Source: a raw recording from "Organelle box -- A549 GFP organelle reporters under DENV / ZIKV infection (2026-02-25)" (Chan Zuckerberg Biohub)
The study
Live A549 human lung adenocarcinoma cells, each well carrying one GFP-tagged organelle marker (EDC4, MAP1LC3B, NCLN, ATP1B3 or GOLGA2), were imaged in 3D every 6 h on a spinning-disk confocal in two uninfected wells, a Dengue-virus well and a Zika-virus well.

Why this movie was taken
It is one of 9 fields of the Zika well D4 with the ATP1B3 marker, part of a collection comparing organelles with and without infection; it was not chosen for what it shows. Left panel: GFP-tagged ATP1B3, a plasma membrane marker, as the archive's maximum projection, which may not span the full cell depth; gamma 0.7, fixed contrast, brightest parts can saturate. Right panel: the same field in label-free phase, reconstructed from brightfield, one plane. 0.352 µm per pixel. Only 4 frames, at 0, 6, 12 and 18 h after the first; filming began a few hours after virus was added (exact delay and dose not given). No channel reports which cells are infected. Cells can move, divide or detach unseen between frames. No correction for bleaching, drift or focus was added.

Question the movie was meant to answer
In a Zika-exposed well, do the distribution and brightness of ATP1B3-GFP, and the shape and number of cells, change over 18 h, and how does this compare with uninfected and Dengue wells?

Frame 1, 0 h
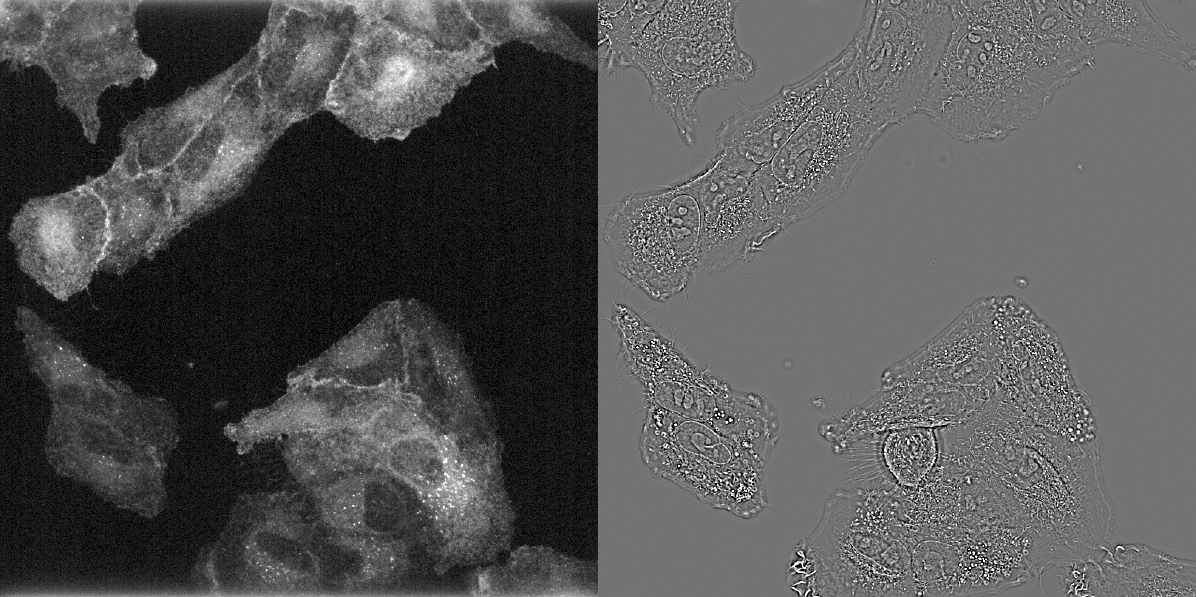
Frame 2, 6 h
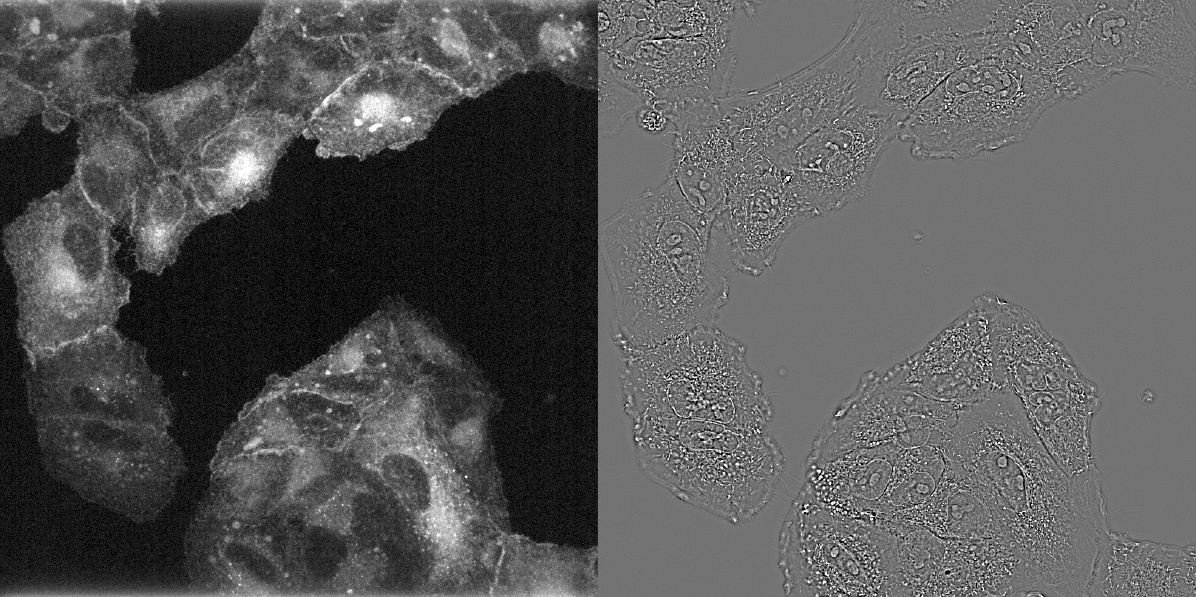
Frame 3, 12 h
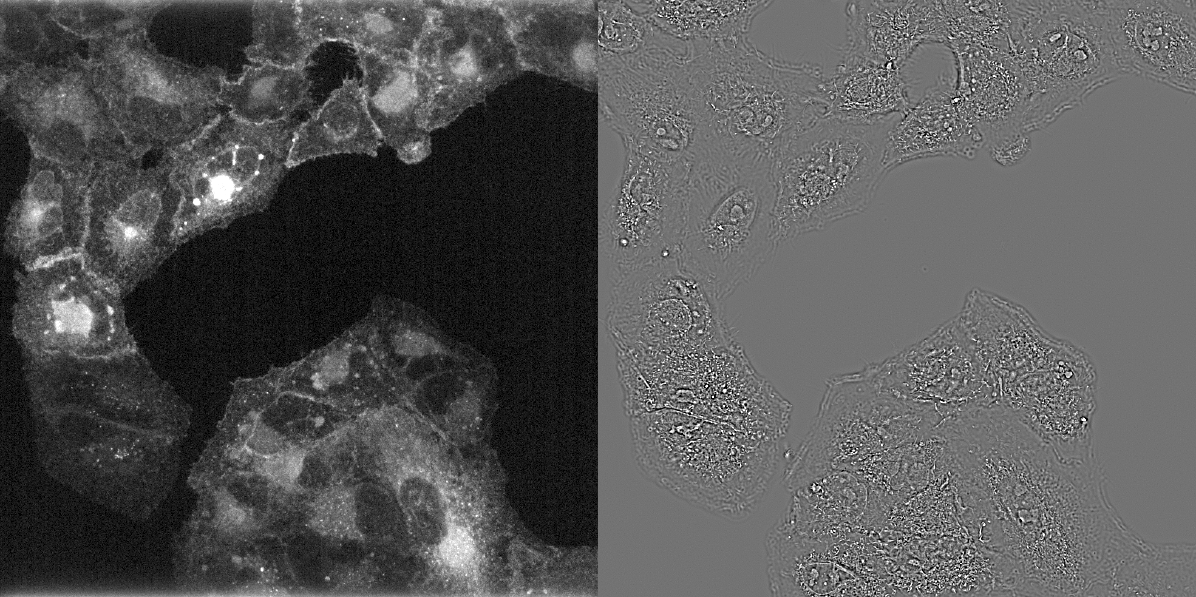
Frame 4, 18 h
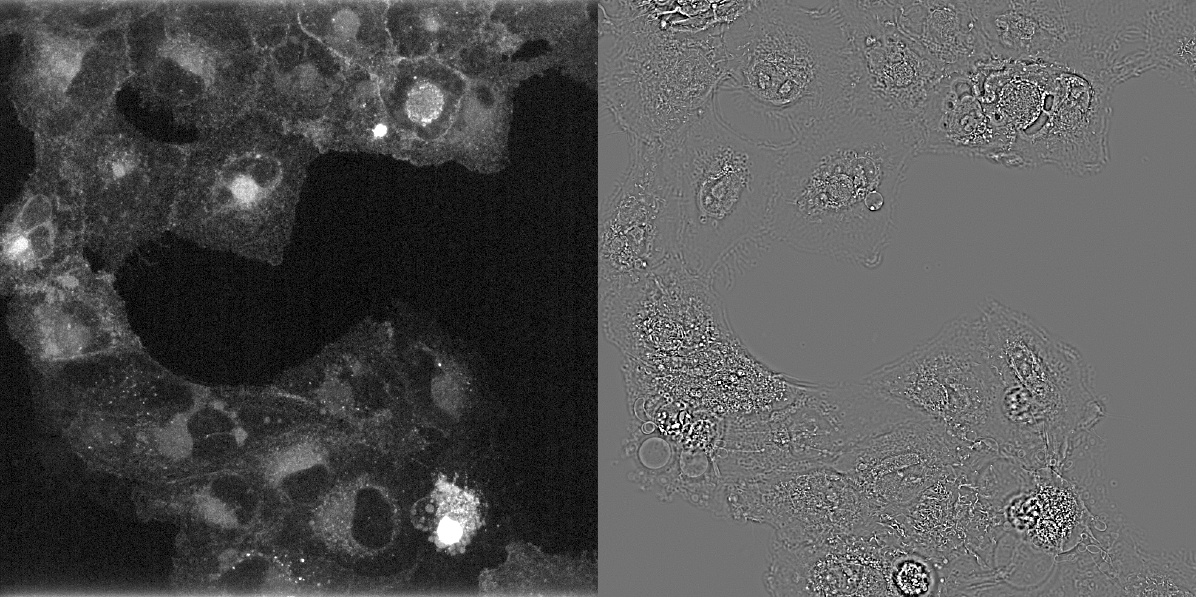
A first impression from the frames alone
ATP1B3 haze becomes a dense juxtanuclear mass ringed by separate bright bodies, some of them on the nuclear rim. Seen: soft haze at 6 h becomes a saturated mass by 12 h, with discrete satellites around the nucleus, while the cell borders stay labelled. A surface pump subunit would not be expected to mark the nuclear envelope and dense bodies. From the earlier notes, ringed masses were also seen in a second Zika field and not in three uninfected fields, and Zika gathers ER clusters beside the nucleus in HeLa cells (PMC10754076). Inference: newly made β3 held in reorganised ER, with satellites as clusters not yet merged. Golgi, endolysosomes or overexpression-driven ER stacking (PMC2737311) could look alike.

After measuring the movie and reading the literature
Zika-well cells pack pump marker beside nucleus
In three fields of one Zika-exposed well, a tagged surface-pump protein gathers in some cells into a dense ball beside the nucleus with smaller bright bodies around it, probably because it is caught in internal membranes that the virus is already known to reorganise.

What is missing comes first: there is no ER, viral or lysosomal stain, no assay of surface against internal protein, and one Zika well. Cause and compartment are inferred.

ATP1B3 is the β3 subunit of the sodium pump. Its β subunits mature in the ER, so haze and a weak nuclear outline are normal, and uninfected cells show both. Nuclear rim label alone is therefore no surprise. The dense mass and micrometre-sized bodies are.

Both named cells show them at 12 h. In cell A the haze goes from 1.6 times cytoplasm to at least 4.3 as its area shrinks from 179 to 84 µm2. Cell B, nearly unsaturated, forms a sharp 153 µm2 mass. Fourteen bodies measured in the two cells are 1.2-2.9 µm wide. B's border stays bright.

In the three Zika fields, 50 of 138 compact masses at 6-18 h have at least three satellites, against 3 of 54 in one Dengue and 3 of 59 in two uninfected fields; in the same Zika fields at 0 h it is 3 of 33. Only about ten of the 50 show the striking picture, judged unblinded, and cell-frames repeat cells. Other measures are weaker: an earlier sharp-mass rule gave Dengue as many hits as one Zika field, and small puncta in Dengue at 18 h match Zika. Zika fields also dim with time, which raises contrast ratios.

Projection matters. It can place a body above or below the nucleus in line with its rim, and fill the core of a ring-shaped mass, so rim attachment and solidity are unproven. It would not by itself make dense bodies in Zika fields and not in controls processed alike. Display saturation cannot explain cell B. No averaging was applied that I know of; excerpting to 6 h frames hides how bodies form.

The best reading (about 70%) is marker held in ER condensed by the virus. The nearest paper opened, PMC10754076, reports ER clusters growing and merging beside the nucleus in HeLa cells, with matching size classes. PMC8699624 adds the bean-shaped nucleus and slower Dengue. Pump β can be retained in the ER of A549 cells under stress. Newly made protein is not supported: B's summed GFP fell, though B may not be the same cell.

Organised smooth ER, Golgi and lysosomes remain possible. What is left as new is a surface pump subunit in such masses, seen in three fields of one well; the record has no paper, and no search hit reported it. A new case of a known kind.

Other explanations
1. Organised smooth ER from marker expression or ER stress, about 12%. For: PMC2737311 describes it in mammalian cells, also with a monomeric tag. Against: 3 of 59 compact masses in the uninfected fields met the rule and none looked ringed. It could also be triggered by infection.
2. Golgi or recycling compartment, about 8%. For: central position; Golgi associates with the Zika compartment; uninfected soft haze. Against: large round mass, bodies and bar in line with the nuclear rim.
3. Lysosomes or autophagic bodies, about 6%. For: round satellites; many of the 50 Zika hits are fine puncta, and puncta occur in uninfected cells. Against: mass shape and rim position.
4. Dying cells concentrating signal, about 3%. For: some bright 18 h cells are rounded or vacuolated. Against: A and B are flat with borders at 12 h.
5. Well or imaging difference without virus, about 1%, not testable with one Zika well; the fields were ordinary at 0 h (3 of 33).

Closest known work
Nearest: PMC10754076 (opened, passages): in HeLa, Zika gathers a tagged ER marker into clusters that grow, merge and converge beside the nucleus; main compartments 50-300 µm2, others <50 µm2; DENV too. Same geometry and course; differs in marker (ER, not a surface protein) and cell type. Left as new: a surface pump subunit in such masses and bodies while borders stay labelled.
PMC8699624 (opened, passages): Zika ER viroplasm beside a bean-like nucleus by 24 h, DENV by 48 h; SNB19 cells, ER and viral stains.
PMC13517270 (opened, passages): NS3 alone forms a similar ER structure; no surface cargo in passages read.
PMC7073107 (opened, passages): high CO2 holds Na,K-ATPase beta in the ER of alveolar cells including A549; no virus.
PMC7363852 (opened, passages): pump inhibitors block Zika; no pump location in passages read.
PMC2737311 (opened, passages): organised smooth ER without virus.
PMC8192048 (abstract only): Na,K-ATPase maturation in the ER.
Other searches showed no title or opening reporting ATP1B3 in Zika compartments.

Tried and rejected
Broad detectors fired on haze, borders and frame edges; not used.
Sharp-mass rule, 6-18 h: Zika 10, 21, 15; Dengue 10; uninfected 0, 2. It did not separate Dengue from ZIKV_0. Dengue hits inspected in a check were mostly junctions.
Compact-spot count, >=2.5x ring, 6-18 h: Zika 11, 18, 10; Dengue 1; uninfected 0, 0; but uninfected1 had 1 at 0 h and ZIKV_5 had 1 at 0 h. At the >=1.5x level Dengue at 18 h (37.6 per 100k px) equals Zika (33.7-48.3), so small puncta are not Zika-specific.
Shape-filtered rule: main count; it finds A and B, but misses an obvious ringed cell in ZIKV_1 at 6 h (near 340,400) and accepts faint puncta.
Summed GFP of B: fell, identity uncertain. A rim profile and two border profiles missed their targets; not used.
No scoring was blind.

